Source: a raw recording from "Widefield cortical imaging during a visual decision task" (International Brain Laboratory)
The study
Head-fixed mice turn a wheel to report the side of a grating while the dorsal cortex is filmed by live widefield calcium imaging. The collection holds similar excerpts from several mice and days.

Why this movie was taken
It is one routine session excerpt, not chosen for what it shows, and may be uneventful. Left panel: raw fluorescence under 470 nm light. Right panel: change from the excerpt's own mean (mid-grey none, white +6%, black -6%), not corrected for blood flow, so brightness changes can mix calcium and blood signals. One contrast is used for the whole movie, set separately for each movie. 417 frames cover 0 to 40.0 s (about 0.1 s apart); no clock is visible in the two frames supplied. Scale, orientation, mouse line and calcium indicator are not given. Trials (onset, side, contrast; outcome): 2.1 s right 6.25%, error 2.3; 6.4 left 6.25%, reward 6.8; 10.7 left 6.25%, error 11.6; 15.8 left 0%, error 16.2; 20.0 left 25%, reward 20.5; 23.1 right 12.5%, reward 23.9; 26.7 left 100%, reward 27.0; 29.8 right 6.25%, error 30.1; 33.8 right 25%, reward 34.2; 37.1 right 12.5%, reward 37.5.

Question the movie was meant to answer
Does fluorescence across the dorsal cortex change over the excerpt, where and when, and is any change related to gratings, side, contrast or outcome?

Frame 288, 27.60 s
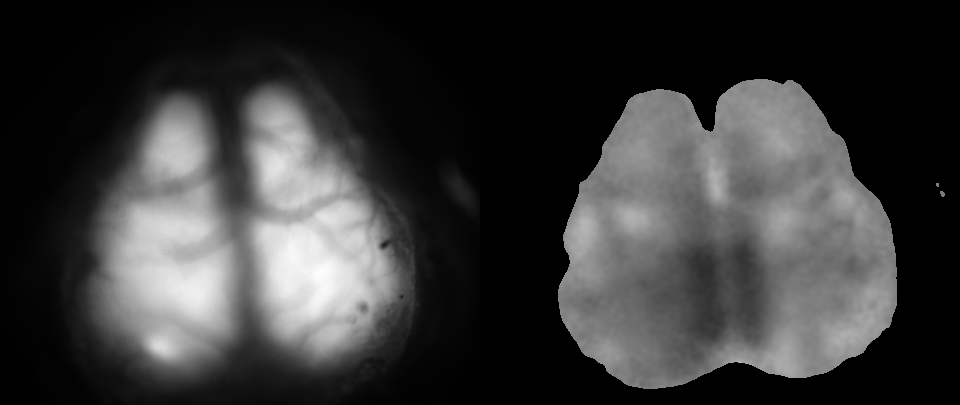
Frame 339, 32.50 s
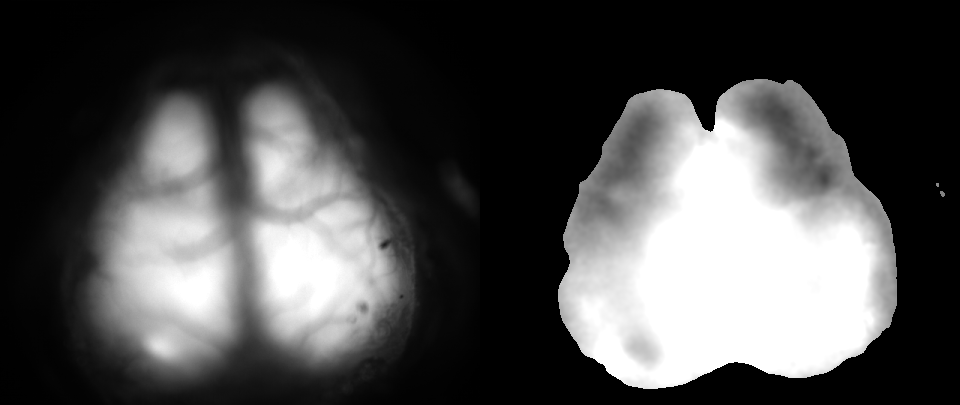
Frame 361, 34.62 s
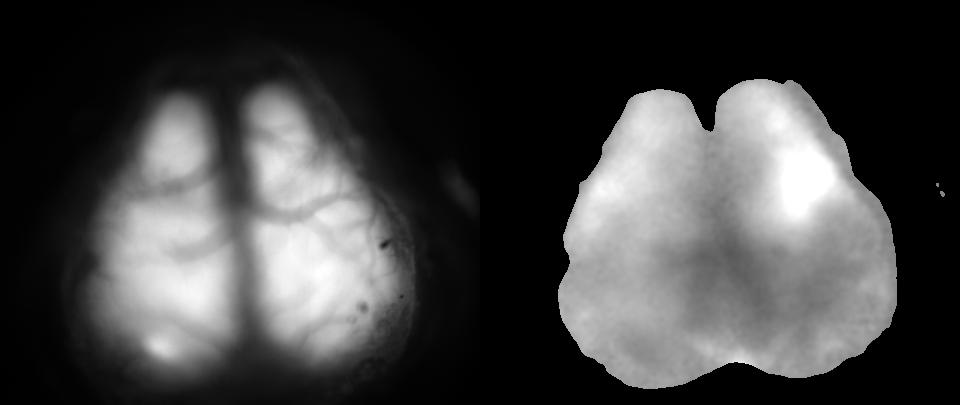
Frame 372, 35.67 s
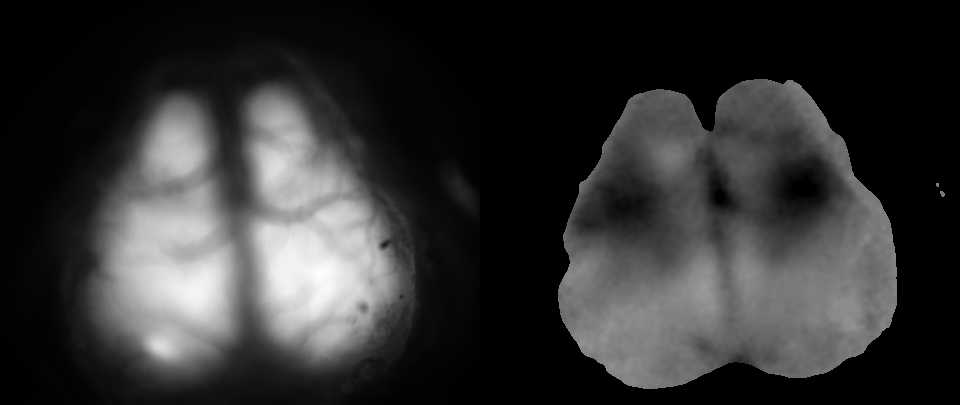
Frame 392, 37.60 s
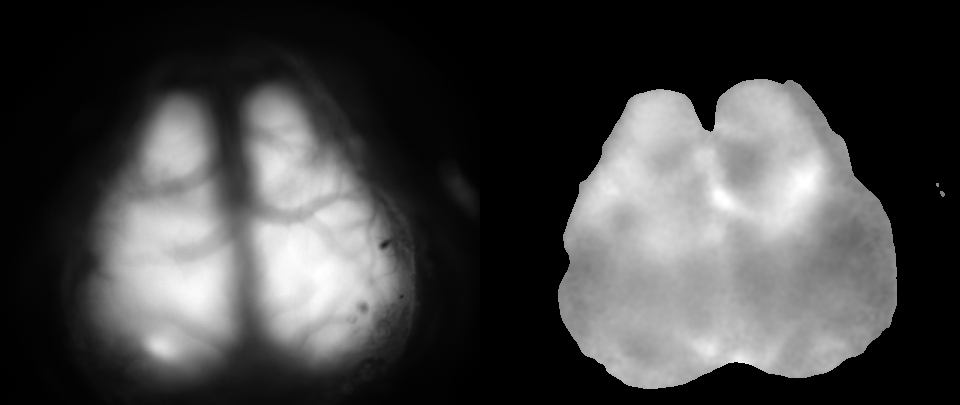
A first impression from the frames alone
A sustained posterior-medial surge follows a confluent frontal quiet state. From about 32.1 s the cortex switches within a few frames from a deep bilateral low (31.92 s) to its largest activation, still saturated at 33.08 s, while anterolateral frontal cortex stays below or near its mean. A smaller version appears at 3.17-3.46 s, with posterior-medial cortex raised and anterolateral cortex dark. Both follow errors (by about 1 and 2 s), but two other errors have no such surge. Tissue rose before the sinus, so calcium is likely, with venous pulses on top. Inference: a retrosplenial/default-mode-like state, arousal, running or a rebound discharge after synchronous silence could do this.

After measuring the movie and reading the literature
One large posterior cortex surge, front stays dim
About two seconds after one wrong choice, the back and middle of a mouse's cortex brightened strongly for about a second and a half while the outer front stayed dim; the front-to-back contrast, but not the strong surge or its detailed pattern, also followed most of this mouse's other errors.

About two seconds after one wrong choice, posterior and medial cortex of mouse FD_36 brightened more than at any other time in the excerpt. In the raw 470 nm panel, retrosplenial regions went from -4 to -5% at 31.4-31.9 s to +7 to +8% at 32.5-33.2 s; central and visual cortex rose to +5-7%, while anterolateral frontal cortex stayed near -2.5%. It is the only retrosplenial bout above +5% in three excerpts of this mouse. The image did not move or defocus. The fast rise, and tissue staying bright when the sinus returns to baseline, favour calcium (inference; no violet channel).

Does it recur? Only in part. In two held-out sessions of this mouse, the broad front-low/back-high map follows 4 of 4 errors and 2 of 15 rewards (p 0.011), and this survives a local baseline. With frontal cortex masked out, the posterior pattern follows 1 of 4 errors (p 0.22), and a template from the 3 s episode gives 0 of 4. So the shared element is mainly a frontal-posterior contrast; the strong surge was seen once. By a region criterion, 6 of 8 FD_36 errors and 3 of 21 rewards show retrosplenial up with frontal below mean.

This does not show an error signal. Retrosplenial change alone does not differ between errors and rewards (p 0.08), whereas frontal change does (p 0.0025). Rewarded mice lick, a confound the IBL authors note. Two errors lack the retrosplenial rise, and similar contrasts occur away from errors. In three other mice the joint pattern follows 1 of 8 errors and 0 of 18 rewards. FD_28 has four large retrosplenial bouts, none error-locked, including during a nine-second unanswered trial, which fits a general behavioural state.

Rebound from silence is weak as a rule: lows at 4 and 17.7 s are not followed by a comparable surge. The two-second delay equals the standard time-out, but other errors do not respond then. The quiescence rule makes wheel turning late in the surge unlikely if this rig follows it; whisking, grooming, posture and arousal are untested.

Excerpt-mean subtraction sets the zero and map correlation exaggerates resemblance, but neither creates the raw event. The nearest paper opened, PMC12408349, reports brain-wide feedback coding from spikes, not this widefield map, in the passages read. My view: a real, ordinary-looking activation of unknown cause, with a modest tie to errors in one mouse. The test needed is many sessions with licking, movement and pupil regressed out and violet correction applied.

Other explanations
1. End of the error time-out. The standard task has a 2 s time-out and this surge starts 2.0 s after the error. Against: errors at 2.3, 11.6 and 16.2 s show no rise at +2 s. 1 event only. About 12%.

2. Negative-feedback or noise signal in retrosplenial/posterior cortex. For: broad map after 4 of 4 held-out errors. Against: posterior-only match 1 of 4, RSC alone not significant, 1 of 8 errors in other mice. About 8%.

3. Rebound after synchronous silence. For: the low immediately precedes the surge. Against: lows at 4.0 and 17.7 s, equal or deeper in frontal cortex, are not followed by a comparable surge, and the 2.9 s version precedes its low. About 8%.

4. Sustained wheel turning. The standard task requires a still wheel for 400-700 ms before a grating, and the surge lasts almost to the 33.8 s grating. If this rig uses that rule, turning at the end is unlikely (inference). Other movement is open.

5. Blood flow, motion or focus as main cause. Shift and sharpness flat, rise fast, amplitude not sinus-led. Blood may shape the low and the flicker; needs the violet channel. About 6%.

6. Epileptiform discharge: sustained and graded here, but untestable without field potentials. About 3%.

7. Default-mode-like state: a label, untested; within the remaining 8%.

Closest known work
Nearest: PMC12408349 (opened in part). Same task; feedback is decodable nearly everywhere, and the authors could not separate reward from licking. It differs in being electrophysiology with short feedback windows. Left as new: a broad front-low/back-high widefield map at about 1 s after errors in one mouse, and one large late surge.

PMC12408363 (opened in part): IBL widefield data, but about the prior.

PMC7758730 (opened in part): wheel-task widefield; 3-6 Hz state follows engagement, with no power difference between correct and incorrect choices. Power before choices, not post-error amplitude.

PMC8324299 (opened in part; abstract): movement-related activity across the whole dorsal cortex in a wheel task. No post-error surge in the passages returned.

PMC10120783 (opened in part): locomotion transitions give broad widefield activation, with M2 behaving differently. A behavioural analogue, on a treadmill.

PMC13313688 (opened in part): early RSC role in context-dependent decisions; a different question.

PMC11116703 (abstract only): retrosplenial component across anaesthesia levels.

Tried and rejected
Camera motion, focus, duplicated frames, stray light and display clipping as causes. Purely vascular event. Rebound as a general rule. A fixed response 2 s after errors. A rule across mice: post-error difference +0.18 versus -1.07 after reward, p 0.34; joint pattern 1 of 8 errors versus 0 of 18 rewards, p 0.31. My earlier claim that the surge map recurs as weaker copies: rejected, because the posterior pattern alone matches 1 of 4 (p 0.22) or 0 of 4 held-out errors.

Could processing produce it? Subtracting the excerpt mean sets the zero, so 'below mean' is relative and one large event lowers the other frames; the raw panel shows the same event, and a 10 s local baseline leaves 4 of 4 matches. Correlating mean-subtracted maps does exaggerate resemblance: a frontal dip alone can raise r (error at 16.2 s: r 0.57 with RSC -2.2%). Excerpts are 40 s, with 8 errors in this mouse; tests were designed after seeing the pattern, without multiple-test correction. ROIs in other mice were placed by eye, so absence there is weak evidence. Two late searches were refused.

